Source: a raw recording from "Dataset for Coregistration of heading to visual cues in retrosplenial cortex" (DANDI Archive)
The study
Awake mice are head-fixed under a two-photon microscope inside an air-floated circular chamber with visual cues on its wall. A motor turns the chamber and the mouse walks along with the floor, so its heading relative to the cues changes while its head stays still. The authors ask how retrosplenial cortex relates the sense of heading to visual landmarks.

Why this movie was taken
It is one of many recordings, from a session in which the wall cues were swapped between recordings (here: stars); it was not chosen for what it shows. Female mouse SKKS091; excitatory neuron cell bodies and neuropil in retrosplenial cortex express GCaMP6s (Slc17a7-Cre), which brightens when a neuron fires. One fluorescence panel, 1.82 µm per pixel, about 690 µm across. The clip runs 0 to 53.7 s in 180 frames, about 0.3 s apart, each averaging 3 raw frames, binned 2x2 and lightly smoothed, with fixed contrast; motion and bleaching are uncorrected. Chamber still 0.0 to 3.8 s, then turning at about 20 degrees/s to the end; back at the starting heading at 22.1 and 40.1 s. Whether the lights were on is not recorded. The excerpt covers under three turns.

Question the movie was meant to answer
Does activity of retrosplenial neurons vary with chamber motion or the mouse's heading, and if so, which cells and when?

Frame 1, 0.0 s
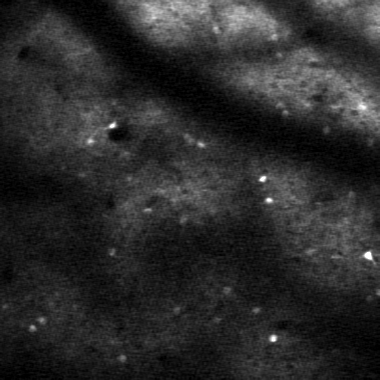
Retrosplenial cortex receives visual input as well as head-direction signals, relayed largely through the anterior thalamus, so its excitatory neurons are well placed to tie a sense of heading to landmarks. When one of these neurons fires, calcium enters through voltage-gated channels and binds GCaMP6s. Fluorescence then rises within a few hundred milliseconds and decays over a second or more, so each flash is a smeared record of a spike burst. At 20 degrees/s, that decay spans tens of degrees of heading.

The chamber is still now, so this is the baseline before rotation. A small number of cell bodies, roughly 10 to 15 µm across, stand out from a diffuse haze of labelled dendrites and axons, the neuropil, which reports summed local activity. Most neurons are dim, as expected if firing is sparse. The brightest somata may be firing, or may simply hold more indicator or resting calcium; one frame cannot separate these. Broad dark bands are probably shadows of surface vessels, whose blood absorbs light, so the uneven neuropil brightness need not mean uneven activity.

The test is whether particular cells brighten when turning begins, which would suggest motion or arousal, or again at the same heading on later turns, which would suggest heading tuning.

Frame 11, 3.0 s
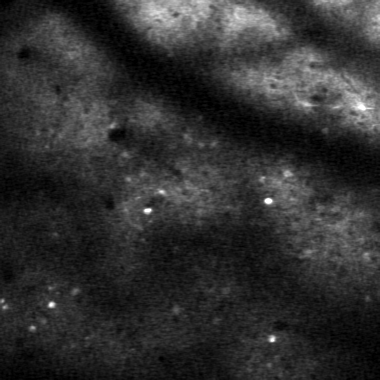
Retrosplenial neurons are changing their firing while the chamber is still, so neither heading nor rotation can explain it. Several somata bright at the start fade over 2 to 3 s: the upper cell of the central pair, the triangular soma near the field's edge, and the two cells at the round dark gap. That pace fits calcium clearance and GCaMP6s decay after a burst that ended, so their earlier brightness was mostly activity rather than high indicator content. The lower cell of the pair stays bright, which suggests continued firing or high resting calcium.

Other neurons take over. A cell left of centre strengthens from the first second. From about 2.1 s a lower-left cell lights up, a third soma appears beside the upper central cell on the side nearer the large vessel, and a curved process, probably a dendrite, brightens beyond that vessel. Over the same second the neuropil rises by roughly a quarter across the whole field, so the local network is probably receiving more input, perhaps with spontaneous movement or arousal, which this movie does not record. A small focal shift could add to this, but cells changing in opposite directions argue against it as the sole cause. Later responses must exceed this spontaneous change.

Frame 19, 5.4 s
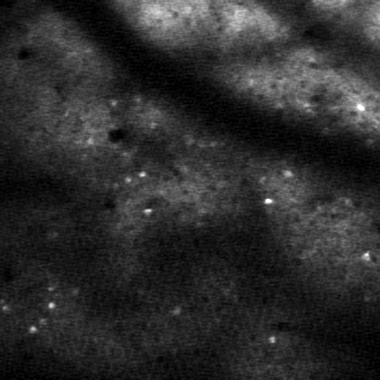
As the chamber begins turning, retrosplenial activity is already raised, and the cells that peak around onset started before it. The third soma beside the central pair, which first brightened before the turn, peaks at 4.2 s and fades by 5.4 s, while the upper cell of the pair stays dim. A small soma above the left-of-centre cell, bright by 3.3 s, and a lower-left cell, bright by 3.0 s, follow the same course. Rotation therefore started none of these responses, although it could have sustained them.

A separate group comes on together at about 5.1 s, after roughly 25 degrees of turn: the triangular soma near the field's edge, cells beside, above and below the round dark gap, and a second lower-left cell. The neuropil, which had stayed high since before onset, peaks briefly with them and falls within 0.6 s. Their shared timing suggests common input, which could come from heading, self-motion or arousal. One pass cannot separate these, and the triangular soma was also bright before rotation.

Beyond the large vessel, a soma and the nearby curved process fade over about 1 s and the soma returns at 5.1 s. Brain movement as the mouse starts walking may contribute. Onset brings no new neuropil rise beyond the one already under way.

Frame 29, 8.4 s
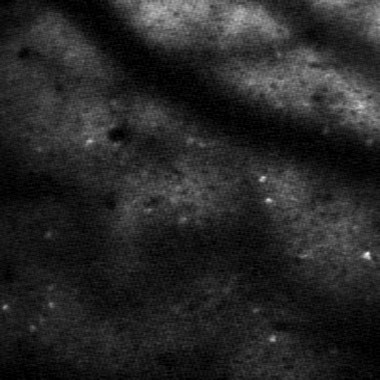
As the mouse turns from about 30 to 90 degrees past its starting heading, one set of active retrosplenial neurons gives way to another. The left-of-centre cell, the two small somata above it, the third soma beside the central pair and most lower-left cells fade over 1 to 3 s, as expected for calcium clearance after firing slows. The neuropil drops by about a tenth by 5.7 s, so shared input probably falls too. The lower cell of the central pair also dims, most clearly between 6.0 and 7.8 s, so its earlier brightness was at least partly activity.

Meanwhile the upper cell of that pair brightens from about 6.3 s and is still bright at 8.4 s, and the cell beside the round dark gap strengthens to about 6.6 s. The triangular soma climbs from 6.6 s, peaks near 7.5 s and has lost about a third of that brightness by 8.4 s. That fits a burst followed by calcium clearance better than firing across a broad range of headings. A cell at the large vessel's margin, near the field's edge, flares only briefly, near 6.9 s.

Such a sequence could reflect heading, but changes before rotation looked similar. Slight movement of the tissue may exaggerate some fading, though the opposite changes in neighbouring cells favour real activity. Repetition from about 24 to 27 s would support heading tuning.

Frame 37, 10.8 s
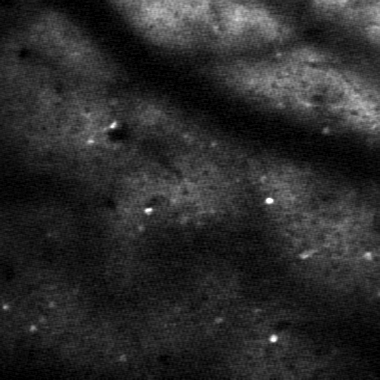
Between roughly 90 and 140 degrees from the starting heading, retrosplenial firing passes to another small set of neurons. The upper cell of the central pair dims by about 9.3 s, while its lower neighbour strengthens until 10.8 s. Such close neighbours diverging suggests they receive different inputs, and argues against a shared focal shift. The triangular soma also fades, ending its response of several seconds, as an elongated cell beside it, probably a soma with its proximal dendrite, brightens.

A left-of-centre soma ramps up from about 9.3 s, and a cell on the upper edge of the round dark gap appears near 9.9 s and is bright by 10.8 s. The bright soma low in the field rises late. These gradual rises fit calcium accumulating during repeated firing. Neuropil stays nearly steady, so a broad arousal surge is unlikely.

Heading tuning remains possible, but the lower central cell was also bright before rotation. Matching headings return at about 26.4 to 28.8 s and 44.4 to 46.8 s.

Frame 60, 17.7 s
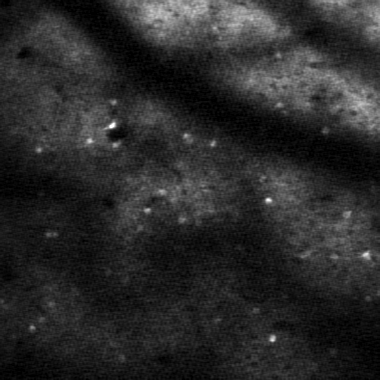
Between roughly 140 and 275 degrees from the starting heading, retrosplenial activity shifts from a few strongly active neurons to many weaker ones. The left-of-centre soma and lower central cell stay bright until about 15.3 s, then dim. For several seconds, then, they probably kept firing, because a single burst's calcium would have cleared sooner, and they span far more heading than a narrow tuning curve would. The soma low in the field also declines late.

From about 14.4 s, somata around the round dark gap and above the left-of-centre cell brighten one after another, and by 17.7 s several more appear toward the large vessel. The cell on the gap's upper edge dips near 13 to 14 s, then recovers. The triangular soma fades, then fires again by 16.5 s, so a single preferred heading explains it poorly.

Neuropil stays nearly steady. A slow focal drift could reveal several faint cells together, but their staggered timing suggests real activity too. Matching headings near 34 to 36 s will test this.

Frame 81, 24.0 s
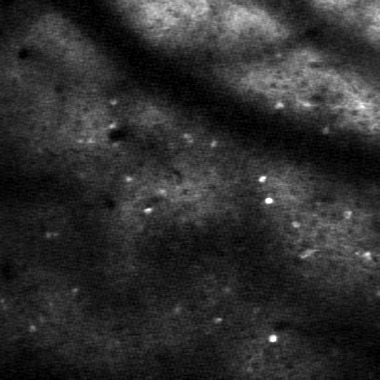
As the mouse completes its first turn and moves about 40 degrees past its starting heading, some retrosplenial neurons repeat earlier activity, but the cells that dominated the first pass do not. The left-of-centre cell is bright by 21.9 s, peaks near 22.8 s and begins to dim by 24.0 s, resembling its decline early in the first turn. The fainter of the two small somata above it and the curved process beyond the large vessel also return. Yet the brighter of those two somata, the third soma beside the central pair and the lower-left cell, all strongly active around rotation onset, stay dim at the same headings. Their first responses therefore fit a passing state or input better than heading, and the left-of-centre cell also fired through much of the opposite headings.

Other cells fit poorly too. The upper central cell brightens strongly between 22.8 and 24.0 s, although it was dim at the matching headings near 5 s. The triangular soma weakens around 22 s, and the low soma becomes very bright late.

The dimming of several cells at 19.8 to 21.0 s is partly a focal shift: toward the field's edge one soma vanishes as another appears, then the first returns. The renewed brightness at 21.9 s is therefore weaker evidence for firing than the rises after 22.8 s.

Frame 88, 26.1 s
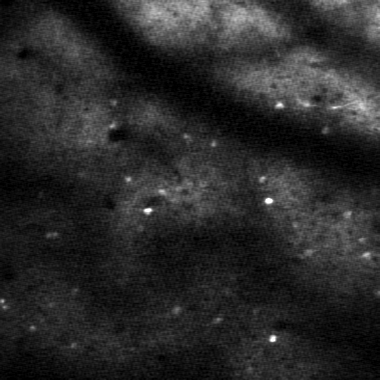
Several retrosplenial neurons do the opposite of what they did at these headings on the first turn, which weakens a fixed heading code for them. Between about 40 and 80 degrees past the start, the upper central cell dims steadily while its lower neighbour dips near 24.3 to 24.6 s and then brightens; on the first turn the upper cell rose and the lower one faded. The left-of-centre cell also reverses its earlier decline, dimming until about 24.6 s and then rebounding to bright by 25.5 to 26.1 s. Renewed firing probably drives this, perhaps linked to locomotion or internal state.

A soma at the large vessel's far margin fires strongly, peaking near 24.6 to 25.2 s. It is not the cell that flared near 6.9 s, which lies farther along the vessel and stays dark now, so neither repeats at this heading. The cell on the round gap's upper edge peaks near 24.6 to 24.9 s, also away from the headings where it rose on the first turn. A thin straight process brightens abruptly at 25.8 s, probably a dendrite filling with calcium, though a focal shift could bring it into view. After a brief neuropil rise near 24 s the neuropil declines, so no network-wide surge explains these later changes.

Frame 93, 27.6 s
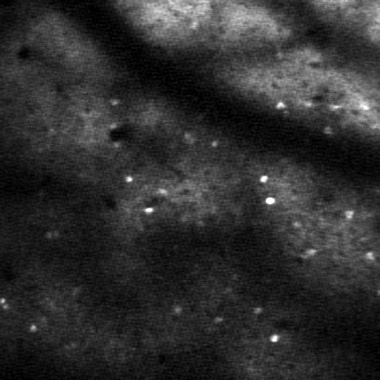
Retrosplenial activity changes little as the mouse turns from about 80 to 110 degrees past its starting heading, until a joint brightening at the end. The lower central cell stays very bright, as it became at these headings on the first turn, but it was already bright at earlier headings this time, so the match is weak. The left-of-centre cell also stays bright, suggesting that both keep firing. The clearest gradual rise is in a soma between the central pair and the field's edge, which strengthens by 27.3 s, while the faint pair among the lower-left cells fades.

At 27.6 s the upper central cell, the triangular soma, the small soma above the left-of-centre cell and several scattered somata brighten together, and the neuropil rises by about a tenth across the field. Shared input could do this, but the tissue shifts sideways by about 2 µm at the same moment, so movement is a serious alternative. The straight process beyond the large vessel lengthens and shortens between frames, then shrinks to a spot as a separate bright spot appears beyond it. Movement through focus could produce that, though a calcium rise in the dendrite is not excluded.

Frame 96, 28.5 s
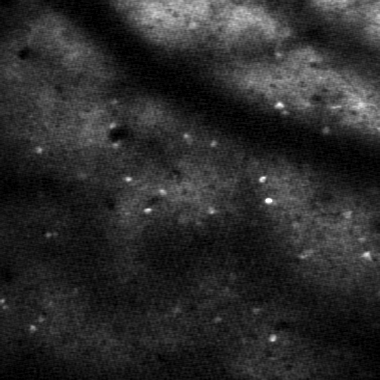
As the mouse turns from about 110 to 130 degrees past its starting heading, a few retrosplenial neurons become active while many fade slightly. A far-left soma appears at 27.9 s and strengthens by 28.5 s; another, between the left-of-centre cell and the central pair, emerges at about the same time. Growth over successive frames fits calcium building up during firing, though focal movement could add to it.

The fading has two parts. The upper central cell and the straight process lose much of their gain by 27.9 s, as the tissue shifts back, so movement probably exaggerated them. The neuropil, the small soma above the left-of-centre cell and the soma toward the field's edge decline over about 1 s instead. That slower pace fits calcium clearance, so part of the joint brightening was probably shared activity.

The lower central cell again stays bright at this heading. The cell on the round gap's upper edge gains only slightly, after fading for several seconds, so it barely repeats its strong onset near here on the first turn. The triangular soma recovers between 27.9 and 28.5 s while the elongated cell beside it weakens, reversing their first-turn exchange. Heading alone therefore explains that pair poorly.

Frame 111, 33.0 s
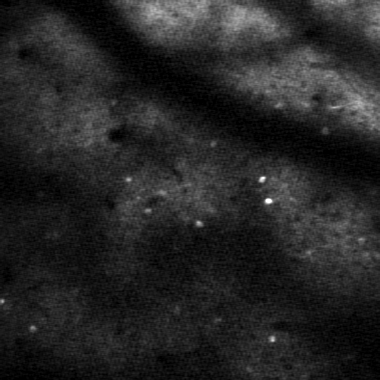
Retrosplenial firing narrows to fewer neurons as the mouse turns from about 130 to 220 degrees past its starting heading. A soma between the left-of-centre cell and the central pair brightens by 29.4 s and stays bright to 33.0 s as its near neighbour fades, so defocus alone is unlikely. Its sustained signal suggests repeated firing. The far-left soma and the cell on the round gap's upper edge fade early, consistent with calcium clearing after brief activity.

The lower central cell stays bright, as on the first turn, but its long activity still makes narrow heading tuning unlikely. The upper central cell brightens by 30.0 to 30.6 s and remains bright, although it had faded before these headings last time. The left-of-centre cell instead dims, where it previously kept firing.

Beyond the large vessel, a soma peaks near 30.0 s and fades by 32.4 s, when the thin process reappears; defocus probably exaggerates this exchange and the triangular soma's late loss.

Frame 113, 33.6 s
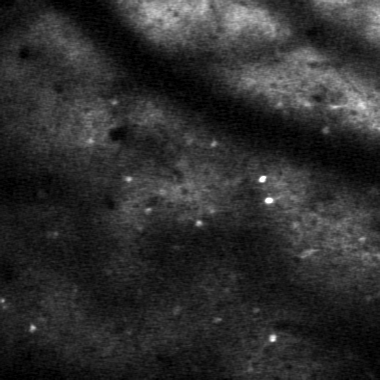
Many retrosplenial neurons and the surrounding neuropil brighten together as the mouse turns from about 220 to 230 degrees past its starting heading. Between 33.0 and 33.6 s the neuropil rises by roughly a fifth across the field, most of it in the last 0.3 s. The cells beside and above the round dark gap at least double, and the low soma and a lower-left soma gain about half, while the left-of-centre cell, the triangular soma and the vessel-margin soma scarcely change. A shared burst of input to part of the network fits such a uneven response.

Tissue movement remains a rival explanation, because the fine pattern of the neuropil shifts slightly over the same frames. It does not become crisper, however, and a small change of depth in evenly labelled neuropil should not brighten the whole field this much. Both may contribute.

The cells at the round gap were active at similar headings on the first turn, but a joint brightening makes that weak evidence for tuning. The elongated cell between the central pair and the field's edge returns slightly earlier, by 33.3 s.

Both central cells stay very bright, so they probably keep firing; on the first turn the lower one was beginning to dim by this heading.

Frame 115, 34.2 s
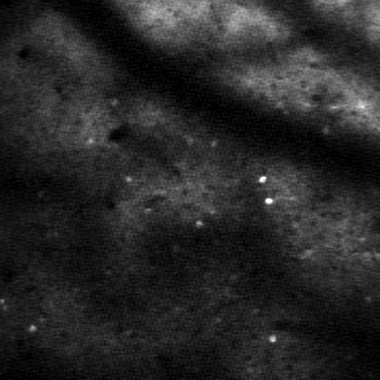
Shared retrosplenial activity subsides as the mouse turns from about 230 to 240 degrees past its starting heading, reversing the joint brightening at 33.6 s. The left-of-centre somata and the low soma fade over 0.6 s, the lower-left cell by less, and the neuropil returns to its earlier level. The triangular soma and the cell below the round gap do not fall, so the dimming is not uniform. Common input ending would produce it, although 0.6 s is fast for GCaMP6s decay in single cells, so tissue movement may exaggerate the fall. The fine pattern of the neuropil hardly changes, which argues against a large change of depth.

As the others dim, a thin process becomes visible beside the lower central cell, probably its dendrite. It may be entering the imaged layer, or calcium may be rising in that branch.

The cell beside the round gap keeps much of its gain, but a rise shared with so many cells remains weak evidence that it returned to a preferred heading. Both central cells stay very bright, probably from continued firing, so nothing here adds evidence for heading tuning.

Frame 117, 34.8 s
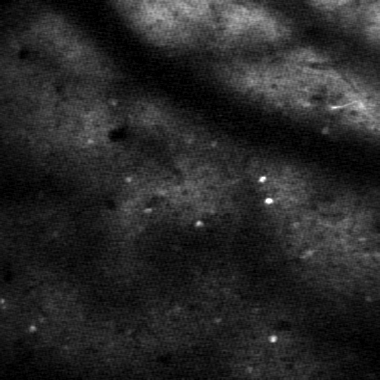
The retrosplenial neurons show no clear change in firing as the mouse turns from about 240 to 255 degrees past its starting heading. The neuropil stays at the low level reached by 34.2 s, so the network is quiet apart from a few persistently bright cells. What changes is mainly which thin processes are visible. The branch beside the lower central cell largely disappears by 34.5 s, too fast for calcium clearance and GCaMP6s decay alone, while that soma stays bright. This favours slight tissue movement over a calcium rise in the branch.

Beyond the large vessel, the straight process brightens at its inner end by 34.5 s and is continuous by 34.8 s. It does so while the neuropil around it stays flat and keeps nearly the same fine pattern, so calcium entering that dendrite is at least as likely as a change of depth.

Both central cells remain very bright, probably from sustained firing, though they may be too bright on this fixed contrast to reveal modest changes. The left-of-centre cell and those around the round gap stay dim, so the brief brightening at 33.6 s still offers little support for heading tuning.

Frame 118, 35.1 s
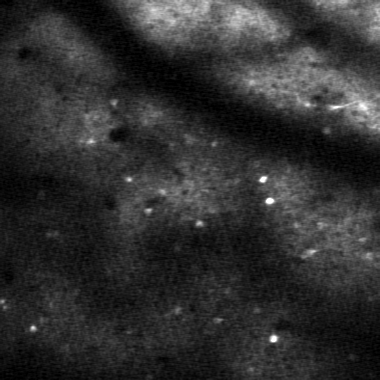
Retrosplenial neurons and neuropil brighten abruptly as the mouse turns from about 255 to 260 degrees past its starting heading. Within a single 0.3 s step the neuropil rises by more than a fifth across the whole field, the largest step so far, and the left-of-centre somata, those around the round dark gap, the low soma and the elongated cell toward the field's edge all strengthen. Beyond the large vessel, the curved process lights up as a compact spot with a thin branch, and the straight process extends, probably dendrites filling with calcium. A shared burst of input, perhaps with a movement or a change of arousal that this movie does not record, explains the breadth and speed of the rise best.

Tissue movement may add to it, since the layer shifts sideways by about 1 µm and its fine pattern changes slightly. But the neuropil brightens everywhere without becoming sharper, which return to focus would not predict.

The soma between the left-of-centre cell and the central pair changes little, as does the faint one at the vessel margin, so cells respond unequally. Cells around the gap were also active near this heading on the first turn, but a joint rise remains weak evidence for tuning. Both central cells stay very bright, so their sustained activity continues.

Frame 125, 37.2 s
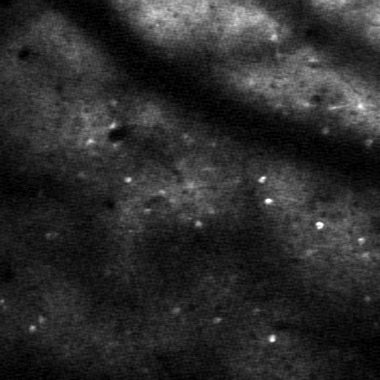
A retrosplenial neuron between the central pair and the field's edge switches on as the mouse turns from about 260 to 300 degrees past its starting heading. Its soma is faint at 35.1 s, very bright at 35.4 s and still bright at 37.2 s, while the central pair barely changes at onset. A strong burst followed by continued firing fits this well. It lies about 100 µm from the triangular soma, which stays dim, and it was dark at these headings on the first turn, so this is not a repeat.

The neuron does not fire alone. The shared rise that began at 35.1 s continues, with the neuropil still high at 35.4 s before it subsides, and a soma beyond the vessel and another at its margin come on at the same step. A lower-left soma peaks at about 36 s. Cells around the round gap remain bright until about 36.6 s, as expected for calcium clearing after a common burst.

A cell on the gap's upper edge and one near the field's edge strengthen later, by about 36.6 s, so not every cell shares one trigger. The upper central cell dims modestly by 37.2 s and the elongated cell fades. Reduced firing is likely, though slight movement of the tissue may contribute.

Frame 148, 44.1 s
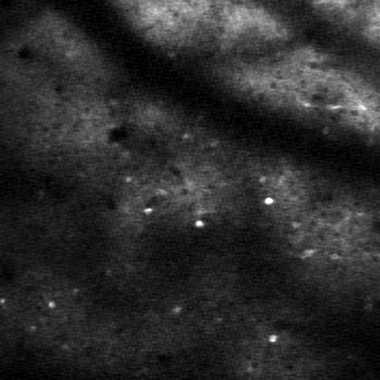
Retrosplenial firing passes between neurons as the mouse turns from about 300 degrees, through its starting heading, to about 80 degrees beyond it. The soma that switched on at 35.4 s fades to half by about 39.5 s, while the central pair stays bright, as expected for calcium clearing after its burst.

The soma between the left-of-centre cell and the central pair strengthens from 38.4 s and remains bright, suggesting repeated firing. The left-of-centre cell rises near 39 s, dips by 42 s and rises again near 43 s, more like separate bursts. The upper central cell dims mainly after 41.7 s while its lower neighbour stays bright. This repeats the second turn near these headings but opposes the first, so the reversal noted at 26.1 s no longer rules out heading influence, though turn-dependent state could also explain it.

Beyond the large vessel, a soma-like spot and adjoining processes brighten together, peaking near 40.8 s before partly fading. Calcium entering one neuron and its dendrites could do this, but depth drift may contribute. A lower-left soma appears by 42.9 s and strengthens by 44.1 s; it last fired around rotation onset, at other headings. Neuropil shows no sustained surge, so a broad arousal response is unlikely.

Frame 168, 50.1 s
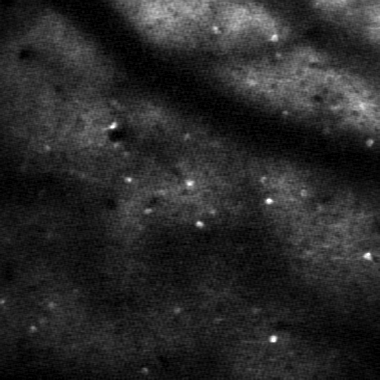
Retrosplenial activity moves to another set of neurons as the mouse turns from about 80 to 200 degrees past its starting heading. At 45.0 s the neuropil rises by about a seventh across the field, and by 45.6 s the cell on the round gap's upper edge, a cell at the large vessel's margin and one in the strip beyond it come on, so they probably share input. These three strengthen again to about 49 s, when a second soma beyond the vessel also fires strongly.

The round-gap cell also rose near 120 degrees on the first turn. On the second it gained only slightly there, after a larger peak near 50 degrees, so its tie to heading is weak. The triangular soma returns by 46.2 s and peaks near 48.3 to 49.2 s; at those headings it was fading on the second turn and dim on the first.

Between 45.0 and 46.2 s the straight process beyond the vessel and the elongated cell fade, by calcium clearance, slight depth drift or both. The elongated-triangular exchange noted at 28.5 s may therefore partly reflect cells at different depths.

The left-of-centre cell dims mainly after 48.0 s, while a soma between it and the central pair, above the one already active, is bright from 49.5 s. Such opposite changes favour real firing differences between cells.

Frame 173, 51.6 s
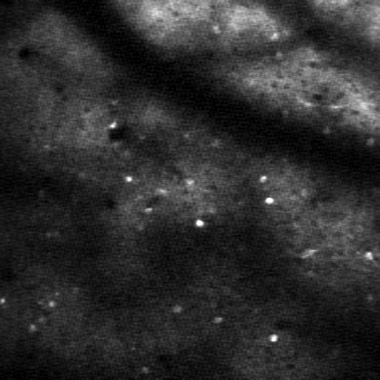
The upper central retrosplenial neuron fires as the mouse reaches about 230 degrees past its starting heading. Its soma is a faint ring through 51.3 s, then bright at 51.6 s. The ring, probably indicator in cytoplasm around a dim nucleus, shows the cell was already in the imaged layer. With its lower neighbour steadily bright, a spike burst explains the jump better than refocusing. On the second turn this cell came on near the starting heading, strengthened again near 110 and 160 degrees and was already bright by 230, so its onset is not fixed to one heading.

The soma that was bright at 50.1 s between the left-of-centre cell and the central pair dims by about a quarter, while the one below it strengthens, so their activity differs.

At 51.6 s the neuropil also rises by about a tenth, and the straight and curved processes beyond the large vessel, the elongated cell and the triangular soma all strengthen, the last after dimming until about 50.7 s. A brief shared input fits this, because the fine pattern of the neuropil stays nearly unchanged, though a slight depth shift could contribute. The elongated and triangular cells rising together shows that their earlier exchange is not a fixed opposition.

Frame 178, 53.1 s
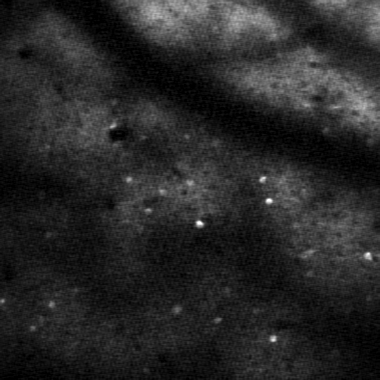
Retrosplenial firing continues in a few neurons while many others dim, as the mouse turns from about 230 to 260 degrees past its starting heading. The upper central cell brightens further to about 51.9 to 52.2 s, then declines modestly by 53.1 s. That fits a short burst followed by calcium clearance, and supports the reading that its jump at 51.6 s was firing. The triangular soma strengthens until about 52.5 s, and the lower central cell and the active soma between the left-of-centre cells and the central pair stay bright, probably through continued firing.

The neuropil loses the tenth it gained at 51.6 s, so the shared input has probably ended. A soma below the round dark gap fades over about 1 s, a pace compatible with GCaMP6s decay, while the cell on the gap's upper edge drops mainly after 52.8 s. The curved process and faint somata beyond the large vessel also weaken, as does the elongated cell, which fits the same subsiding activity, though a small depth shift could add to these losses. No new cell switches on at this heading, so the interval adds little evidence for tuning.

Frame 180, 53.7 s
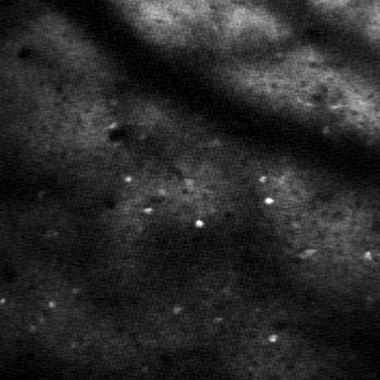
Retrosplenial activity shifts slightly among neighbouring neurons as the mouse turns from about 260 to 270 degrees past its starting heading. Of two left-of-centre somata, the upper brightens by 53.4 s and the lower by 53.7 s, while two fainter somata between them and the central pair fade slightly. Renewed firing could explain these rises, because the neuropil stays flat. The elongated cell brightens a little as the triangular soma dims, and processes beyond the large vessel become clearer, so slight depth movement may contribute.

The upper central cell keeps dimming, consistent with calcium clearing after its burst, while its lower neighbour and the active soma nearest the left-of-centre cells stay bright.

Across nearly three turns, single neurons clearly change activity, but none convincingly repeats at one heading alone. Rotation onset brought no new neuropil surge; the neuropil was already raised, and later rose briefly several times while the chamber turned steadily. The round-gap cell rose strongly near 120 degrees on the first and third turns but barely on the second, so it is a weak candidate. Confirming tuning would need motion-corrected traces over more turns.

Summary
Retrosplenial excitatory neurons combine visual and head-direction input. Their firing lets calcium bind GCaMP6s, leaving flashes that outlast spikes by a second or more. Here a few neurons fired at a time, and the active set kept changing. At 0.0 to 3.0 s, with the chamber still, several cells faded as others brightened, and the neuropil rose by about a quarter. It was still high at rotation onset (3.8 s), which brought no further sustained rise, and it fell after 5.1 s.

A third soma beside the central pair, a small soma above the left-of-centre cell and a lower-left cell began before rotation and peaked around its onset. The first two never returned; the third did so only weakly, near 44 s. The upper central neuron was dim from about 3 s to 21 s apart from a brief rise near 8 s, bright for most of 22 to 42 s, and fired again at 51.6 s.

Short field-wide rises of neuropil with many cells recurred during steady turning, notably at 33.6, 35.1 and 45.0 s. Shared input probably contributes: the neuropil brightened everywhere without sharpening. Small tissue movements accompanied some of these rises and may add to them.

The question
Partly. Single neurons clearly change activity during rotation, but the movie does not show that motion or heading causes this. Similar changes occurred before turning, and no new population response marked its onset.

Heading matches are poor. Across 80 bright spots, mostly somata, activity repeated at the same headings no more often than chance: 4 passed a test expected to pass 4 by luck, although simulated tuning was easily found. The round-gap cell rose near 120 degrees on the first and third turns, barely on the second, and was also bright at 0.0 and 17.7 s. The soma that switched on at 35.4 s was dark at matching headings on the other turns. Tissue movement, unrecorded state and fewer than three turns prevent a firm answer; weak tuning could be missed.

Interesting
1. Two central neurons about 40 µm apart behave differently: the lower is bright for most of the clip, dimming to about a third near 7.8 and 21 s, while the upper switches on and off. They may differ in input or excitability. I am fairly confident they differ in activity, but not why. Paired recording or spike inference with a structural label would help.

2. The soma that lit at 35.4 s joined a field-wide rise and is a bright ring at 37.2 s, probably cytoplasmic indicator around a nucleus. A burst during a transient shared input is likely; its trigger is unknown. Many turns with pupil and running measurements could test this.

3. Two somata left of the central pair are prominent at 33.0, 37.2 and 53.7 s but faint or absent at 0.0 and 17.7 s. The active ensemble may drift over tens of seconds, or the imaging plane may. Confidence is low; volumetric imaging with a static red marker would separate these.

